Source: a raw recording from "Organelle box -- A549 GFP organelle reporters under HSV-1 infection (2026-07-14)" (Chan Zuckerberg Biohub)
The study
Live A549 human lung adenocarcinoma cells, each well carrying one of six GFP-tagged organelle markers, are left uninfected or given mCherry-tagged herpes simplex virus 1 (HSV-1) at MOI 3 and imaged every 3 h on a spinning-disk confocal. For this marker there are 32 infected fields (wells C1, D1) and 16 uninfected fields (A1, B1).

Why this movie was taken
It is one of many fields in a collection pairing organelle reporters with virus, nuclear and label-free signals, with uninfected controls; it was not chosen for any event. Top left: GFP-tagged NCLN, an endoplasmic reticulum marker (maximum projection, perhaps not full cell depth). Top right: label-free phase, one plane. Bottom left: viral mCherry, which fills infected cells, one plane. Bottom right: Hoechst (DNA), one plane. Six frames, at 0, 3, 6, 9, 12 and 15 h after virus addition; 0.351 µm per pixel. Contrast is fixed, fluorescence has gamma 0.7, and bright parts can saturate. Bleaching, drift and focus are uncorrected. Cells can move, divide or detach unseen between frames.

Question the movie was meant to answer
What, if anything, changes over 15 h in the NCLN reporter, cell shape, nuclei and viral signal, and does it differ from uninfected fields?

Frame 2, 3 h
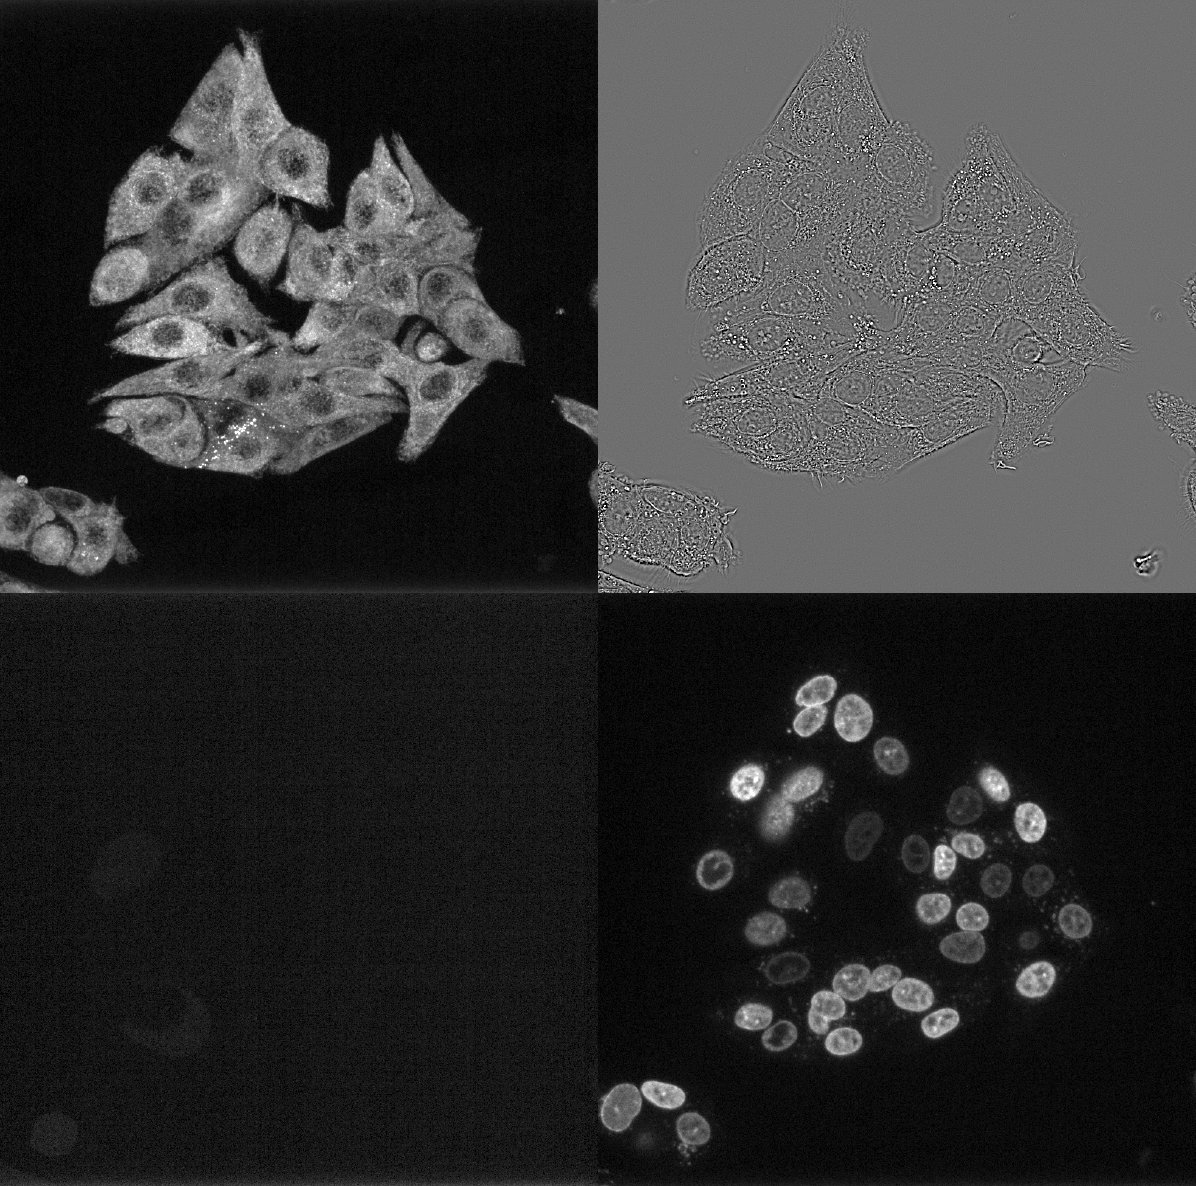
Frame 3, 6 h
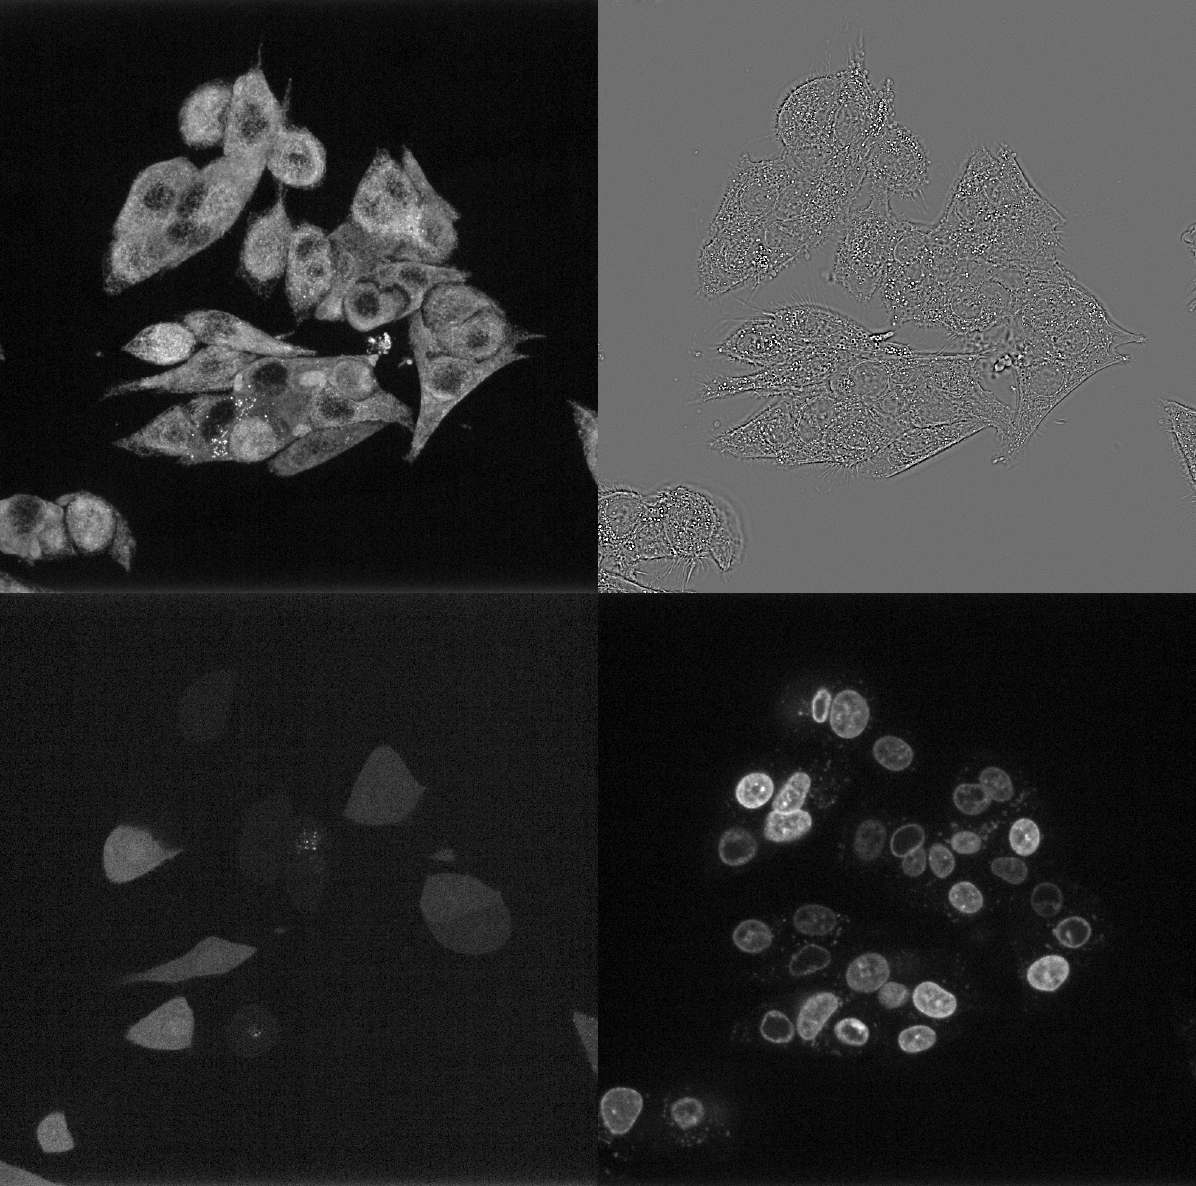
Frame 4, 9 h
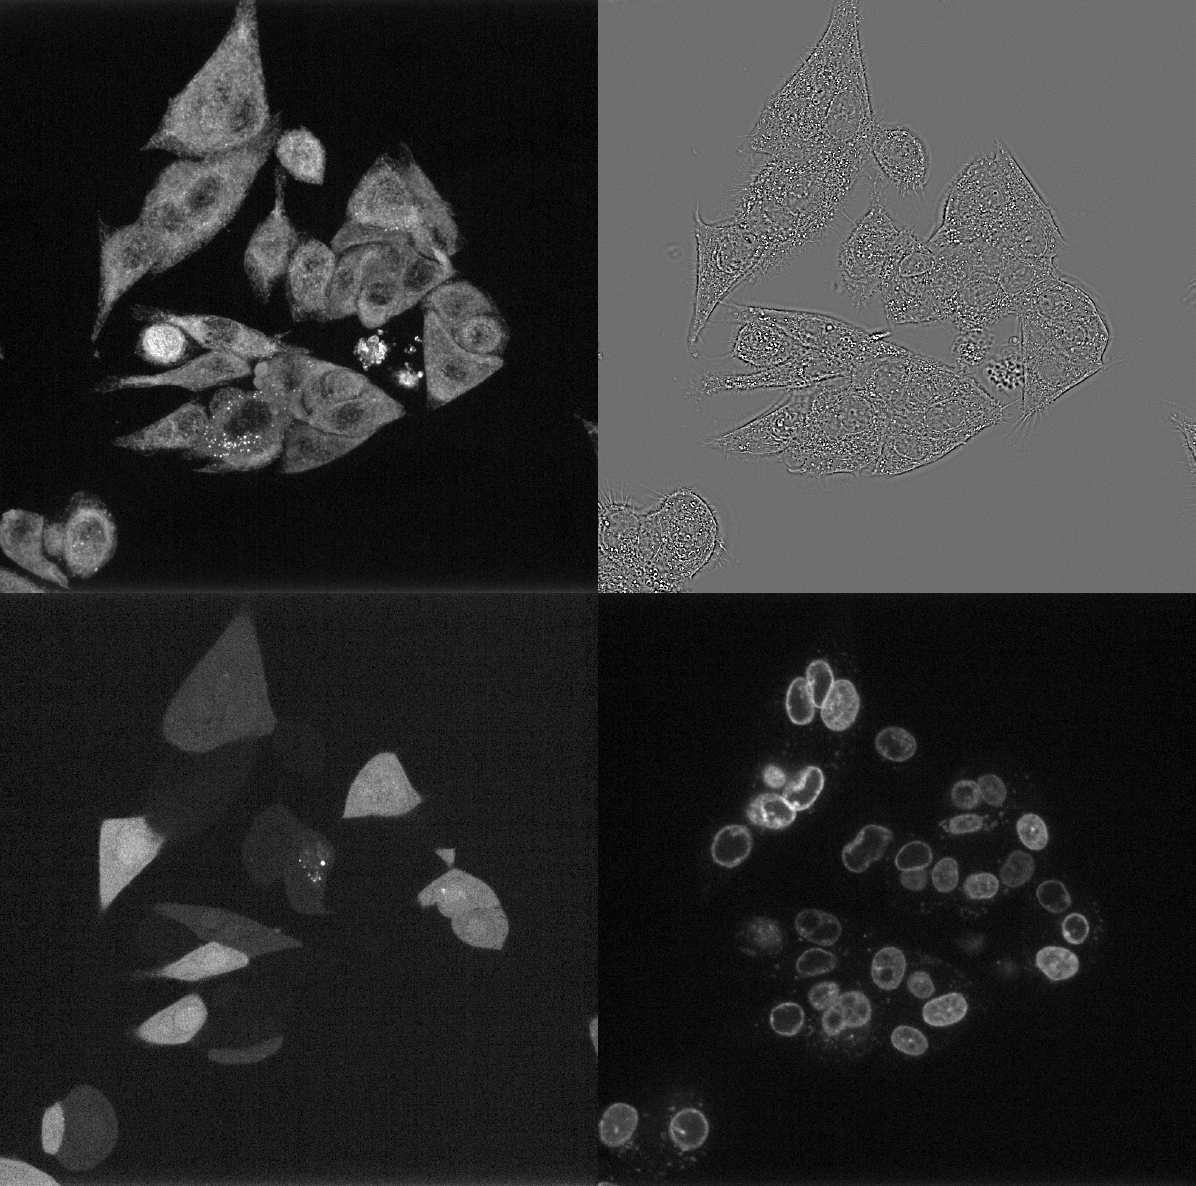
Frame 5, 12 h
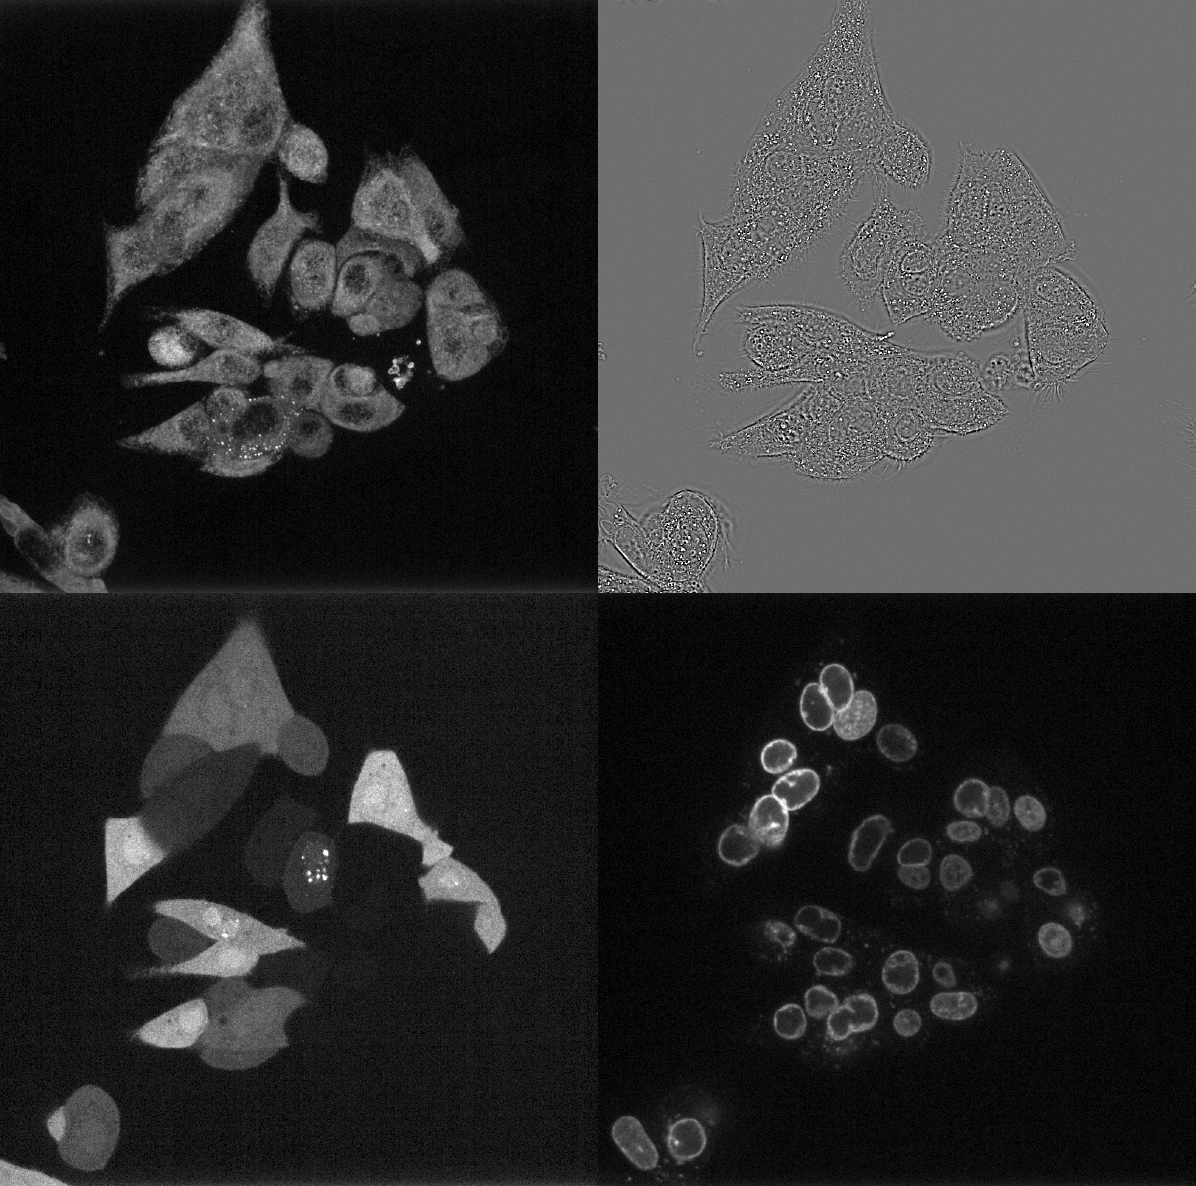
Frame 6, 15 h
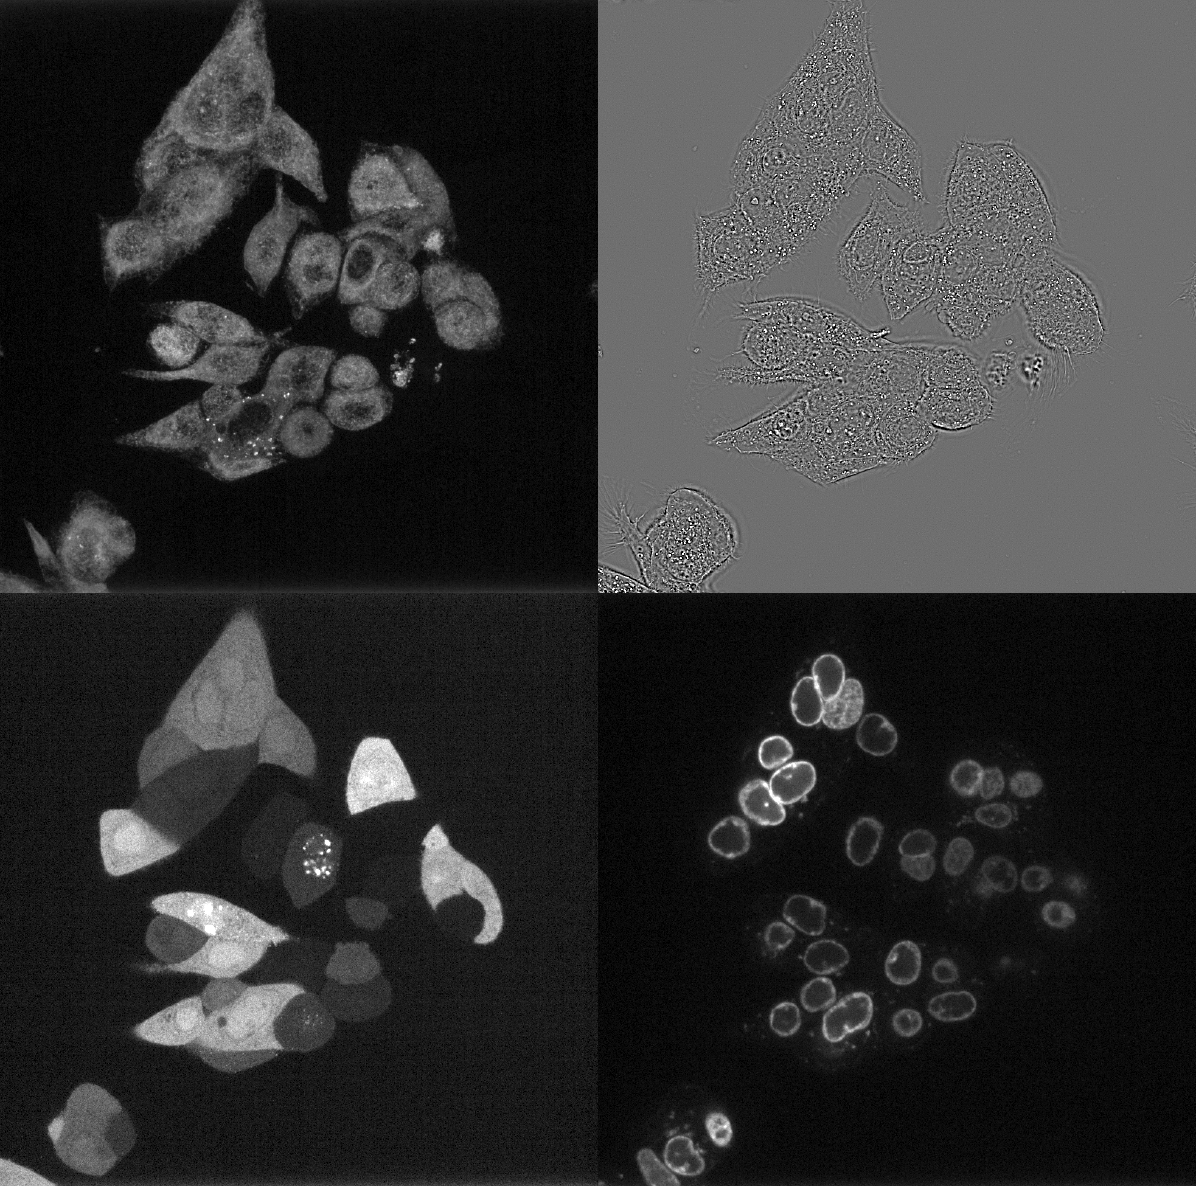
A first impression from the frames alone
Discrete mCherry inclusions grow inside both nuclei of a cell whose diffuse reporter stays weak. Seen: foci appear by 6 h in the rimmed nucleus, lie in both nuclei by 9 h, and become larger and brighter by 15 h, while the surrounding cytoplasm stays dim. Few other cells show comparable foci, including much brighter ones. Known: some fluorescent capsid-protein fusions aggregate in the nucleus, but the tagged protein here is not stated. Inference: viral protein may be trapped in nuclear aggregates or assembly sites instead of spreading through the cell, which would make this cell a distinct infection state and not simply a late one.

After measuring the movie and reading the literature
Bright viral-reporter spots in a minority of nuclei
In about one in ten herpes-infected nuclei the red viral signal, which usually spreads evenly through the cell, also gathers into bright spots, which resembles the known clumping of a tagged virus capsid protein and is not shown to be a new kind of infection.

What was not testable comes first. The mCherry construct is unnamed, there is one mCherry plane, and no capsid stain or release assay, so the cause of the spots is inferred. My own test for a nuclear-seeking tag did not hold up: under equal filtering the nuclear/cytoplasmic ratio does not differ clearly between 7 focus and 44 non-focus nuclei (p = 0.10).

What is seen. The central cell has two nuclei in one ER outline. It has no viral spots at 0 or 3 h. At 6 h spots fill the nucleus whose DNA has moved to its edge; by 9 h they also lie in the second nucleus; by 15 h they are large and bright. Their integrated signal rises about nine-fold, a lower bound because of saturation, while the cytoplasm stays faint. GFP is not raised at the spots.

Could the image processing make them? mCherry is a single plane, so the spots are not a projection of mCherry. Gamma and saturation alter apparent size and growth but cannot create spots that are absent in uninfected fields. A single plane can add or remove foci as nuclei shift, so exact growth, merging and the lag between nuclei are uncertain, and 'inside' rests on spots and DNA overlapping in x-y.

How common. By eye, 15 of 142 mCherry-positive nuclei in four infected fields have foci at 15 h, about 13 cells. All 4 infected fields have them and 2 of 2 uninfected fields do not. They are not confined to weak cells: nucleoplasmic signal is 54 v 50, p = 0.66. Implanted faint spots were recovered in 71 of 71 nuclei below a diffuse level of 80 but 19 of 44 above it, so bright nuclei may hide more.

What it may be. Tagged VP26 forms nuclear aggregates in HSV-1 and PRV, and PRV VP26-fusion stocks can be mixed; nuclear-punctate and cell-filling red reporters side by side are known from deliberate dual infection. One C_1_7 cell with a beaded rim and a neighbour outlined by puncta favour a structural protein. Against it, edge puncta also occur beside cells without visible nuclear foci, most nuclei look evenly filled, and the ratio test is null. Aggregated free mCherry remains a serious rival. A trapped, non-spreading infection state was not tested, and the claimed contrast with bright cells does not hold across the sample.

Verdict. Real, recurrent in the sampled infected fields, and a new case of a known kind with uncertain cause. Practical use: do not treat this mCherry as purely cell-filling. The construct's identity, z-stacks and VP5 staining would decide.

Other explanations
1) Free, cleaved or truncated mCherry co-aggregating in nuclear inclusions, without a structural fusion: about 30%. For: even filling in most cells and the null fair ratio test. Against: beaded rim and edge puncta. 2) A distinct state with viral protein trapped and spread blocked: about 10%. Against: focus nuclei do not have a weaker diffuse signal (54 v 50, p = 0.66); release not measured. The cited cell itself is dim (cytoplasm about 13.5-15.6). 3) Stage or masking: possible. Implanted spots of amplitude 60 were found in 71 of 71 nuclei with diffuse signal below 80 but only 19 of 44 above 80; amplitude 150 gave 71 of 71 and 34 of 44. So absence is informative in dim and middling nuclei, while bright nuclei may hide foci and 11% may be an underestimate. One round C_1_7 cell lost visible foci after 9 h, but its nucleus also left the Hoechst plane. 4) Autofluorescence, bleed-through, debris: under 5%.

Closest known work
Nearest: PMC3432071 (opened, passages): HSV-1 with fluorescent VP26; nuclear aggregates depend on tag, cell type and time; GFP-VP26 (gD-mRFP) aggregates in 25% of nuclei at 6 h and 70% by 10 h; mRFP-VP26 least prone. Same: nuclear spots from about 6 h, increasing. Differs: fixed cells, known fusion. PMC4664988 (opened): 'assemblons' as dead-end capsid-protein aggregates; mCherry-VP26 in PRV; mixed plaque types and likely compensatory changes in PRV VP26 fusions. PMC3116869 (opened): VP26-mRFP punctate nuclei beside a second virus's cell-filling red reporter, PRV in neurons. PMC5977239, PMC2913958, PMC8673650: search openings only. Left as new: at most, live 3-hourly growth of foci within single A549 nuclei, and a lag between two nuclei of one cell (n = 1).

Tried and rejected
Withdrawn: my earlier nuclear-enrichment claim (focus nuclei were exempted from the ring filter; fair test p = 0.10). Also set aside: an apparent link between foci and dim cytoplasm in a check (13 of 14 focus values below the filtered non-focus median of 55), because the comparison group was filtered and the focus group was not; the nucleoplasm comparison over all mCherry-positive nuclei shows none, though it uses a nuclear and not a cytoplasmic measure and haze raises it. Spot counts in a check include noise in bright cells. A check's detector missed visible focus nuclei and gave three weak false positives in the second uninfected field. A check crashed. A check's detector gave none in controls, but uninfected fields have no mCherry-filled cells, so they do not test noise in bright cells; clusters in infected fields included cell tips and were checked by eye. Cytoplasmic spot pixels in a check at 12-15 h are not interpreted (mask touches neighbours). Dissolution of foci unproven.

